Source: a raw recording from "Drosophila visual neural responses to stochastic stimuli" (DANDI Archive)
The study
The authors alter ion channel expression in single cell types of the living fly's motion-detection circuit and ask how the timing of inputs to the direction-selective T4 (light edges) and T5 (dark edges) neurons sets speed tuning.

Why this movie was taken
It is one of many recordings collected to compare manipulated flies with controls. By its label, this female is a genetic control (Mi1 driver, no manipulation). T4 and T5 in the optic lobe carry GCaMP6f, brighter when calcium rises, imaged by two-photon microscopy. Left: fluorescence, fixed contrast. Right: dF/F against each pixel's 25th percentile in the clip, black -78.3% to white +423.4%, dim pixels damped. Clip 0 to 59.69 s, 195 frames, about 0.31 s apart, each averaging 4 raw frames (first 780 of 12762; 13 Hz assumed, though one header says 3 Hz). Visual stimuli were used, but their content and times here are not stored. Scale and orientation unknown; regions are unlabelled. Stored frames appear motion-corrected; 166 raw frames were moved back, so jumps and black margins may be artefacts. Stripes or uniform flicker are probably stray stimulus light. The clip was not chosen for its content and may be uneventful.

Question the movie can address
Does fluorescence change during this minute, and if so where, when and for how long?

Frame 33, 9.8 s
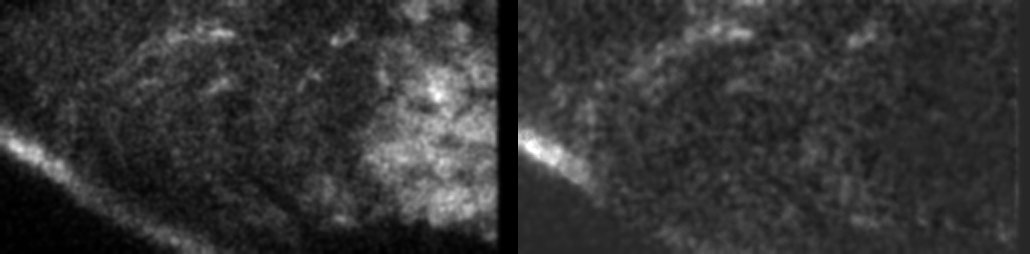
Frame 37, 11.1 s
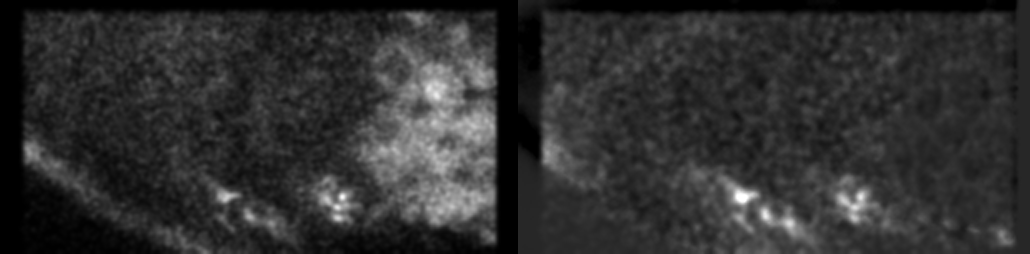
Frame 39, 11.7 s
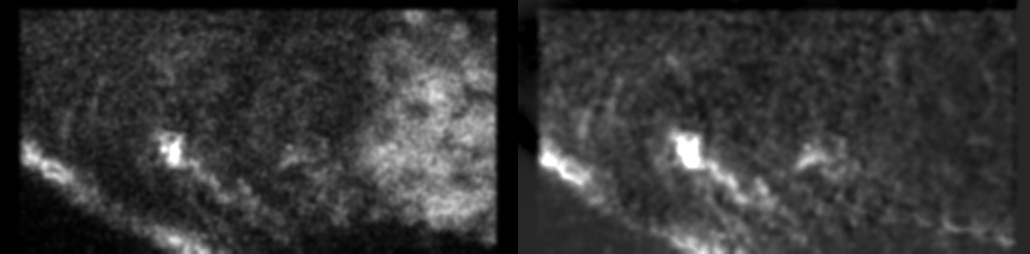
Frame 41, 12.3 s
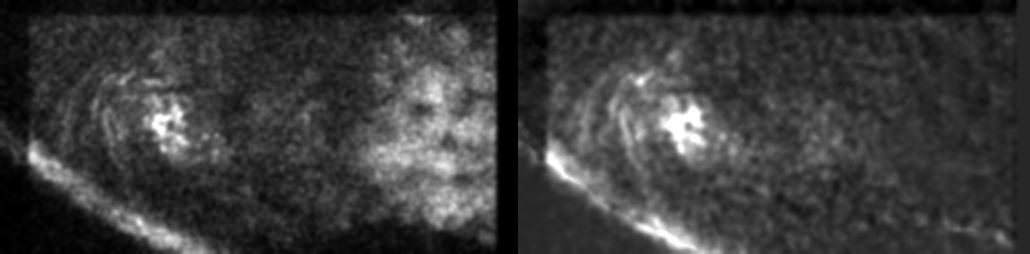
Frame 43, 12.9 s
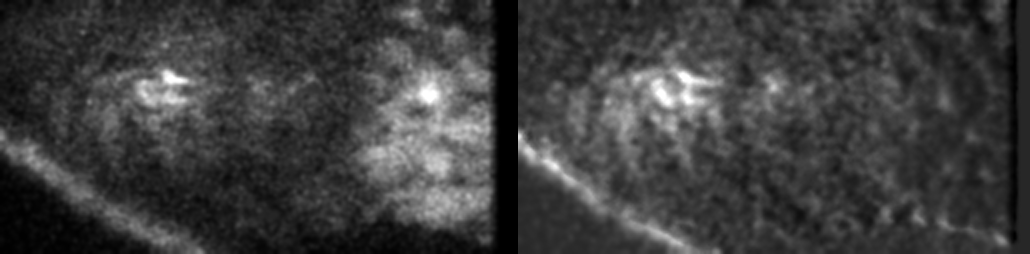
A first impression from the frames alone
The band responds only when stray screen light rises, while the dim territory responds to both polarities. Seen: the band rises several-fold in the bouts starting near 8.6, 32.0 and 56.3 s, when light outside the tissue rises. It stays near baseline in the bouts near 21.5 and 45.5 s, when that light falls. The dim territory is active in all five. Known: T4 prefers light edges, T4 dendrites occupy medulla M10, and T4 and T5 terminals share the lobula plate layers. Inference: the band is T4 dendrites and the territory is lobula plate. This would give a functional anatomical label to an unlabelled recording. Part of the band leaves view in bouts 2 and 4.

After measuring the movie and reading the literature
Medulla-like band answers mainly to brightening
In a fly whose light-edge (T4) and dark-edge (T5) motion cells carry a calcium reporter, a thin band of tissue lit up in all three periods when the screen seemed to brighten and in neither of two when it darkened, while the neighbouring region responded in all five, as expected if the band holds the input branches of the light-edge cells.

What was not tested comes first: there is no stimulus log, no counterstain and no driver for T4 or T5 alone, so the names of the structures and the polarity of the edges are inferred.

The lobe labels two kinds of motion cell. T4 prefers light edges and T5 dark edges; their inputs lie apart and their outputs together. A plane crossing a T4 input layer and the shared output region should hold one structure that answers to brightening and one that answers to both. In this movie the band rose by 109 to 146% in 3 of 3 brightening bouts and in 0 of 2 darkening bouts (-6% and 0%; 24 quiet windows reach 15%), while the territory rose in 5 of 5. With the neighbouring strip subtracted, the band still gains 221 to 275 units in light and nothing in dark. Stray light changes by about 25 units, far too little. Loss of view is excluded by a light and a dark bout with the same margin. Averaging four raw frames and smoothing cannot invent the contrast, though they could hide brief dark responses.

Three of five other movies show the same strong preference: one control and two manipulated flies. Together with the main fly, 12 of 12 light bouts reach 40% or more, and 7 of 8 dark bouts stay at 20% or less. The exceptions matter. Three of the eight dark bouts exceed their own fly's quiet maximum, and the largest, 40% in the Mi4-silenced fly, lies in the band's core. In the slowpoke fly a small dark rise remains after subtraction. So 'only' describes the main movie; 'strongly prefers' describes the four flies. Two movies could not be tested.

The ordinary reading is best: the band is T4 dendrites in medulla layer 10, about 90% likely. The territory is mostly lobula plate, about 80%, but it is mixed: arcs beside it are light-dominated and an upper-left patch dark-dominated. Bout timing is similar in all six movies, suggesting one shared opening stimulus. A slow brightness signal in the band did not repeat.

None of this is new biology. The nearest paper opened, PMC7069908, states both the anatomy and the polarity split, and T4 dendrites have been imaged in the medulla (PMC13096777). The source paper could not be read. What remains is practical: the opening minute may help to label compartments in these unlabelled recordings.

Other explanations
1) Stray light in the band ROI: about 1% for the main movie; the rise is over 10 times the stray step and survives subtraction of the neighbouring strip. It does spoil rec_15983425 and rec_15982573. 2) Frame re-alignment, margins or focus hiding dark-bout responses: about 4%; matched margins in bouts 3 and 4, band visible at baseline, and three other movies agree, although rec_15982294 and rec_15983211 also shift by up to about 10 px. 3) Another T4-only compartment, such as an axon tract: about 5%; a sheet at the tissue edge, apart from the arcs, fits M10 better, but no stain tests this. 4) Edge direction or position rather than polarity: about 3%; dark edges may have been weaker or in other directions here. Intermingled T4 subtypes make this unlikely, but it needs the stimulus log. 5) For the small dark responses: weak T4 responses to darkening, out-of-focus T5 fibres (thin fibres beside the band light up in dark bouts of rec_15982294), or motion; cannot be separated.

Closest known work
Nearest: PMC7069908 (passages opened), a review: T4 dendrites in medulla layer 10, T5 dendrites in the lobula, both to the lobula plate; T4 responds to moving ON edges with little or no OFF response, citing Maisak et al. 2013 (not opened). Same physiology and anatomy; it rests on separate T4 and T5 drivers rather than one unlabelled plane. PMC5582866 (passages opened): same anatomy and polarity. PMC13096777 (passages opened): calcium imaging of T4c dendrites in the medulla in a line that also labels T5, with gratings. PMC13211874 (passages opened): GCaMP6f in T4/T5 axon terminals. PMC8371135 (passages opened): states T4 ON, T5 OFF. Left as new: nothing biological; only the practical labelling of these recordings.

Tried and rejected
Unmasked outside-light ROI: black margins exaggerate the fall at bouts 2 and 4; masking keeps the fall. Whole-band average: mixed different visible stretches, replaced by a common segment. Spread from the territory as the cause of the small dark responses: supported for the main movie, where nothing is left after subtraction, but not for the +0.40 in rec_15982294. Tonic brightness signal: not repeated. Processing: the movie averages 4 raw frames (0.31 s), is smoothed by 1 px and shows the first minute only. Averaging and smoothing cannot create a difference between light and dark bouts, but could hide brief dark responses; dF/F clipping was avoided by using the left panel; the excerpt limits the count to 3 light and 2 dark bouts, the last light bout cut short.

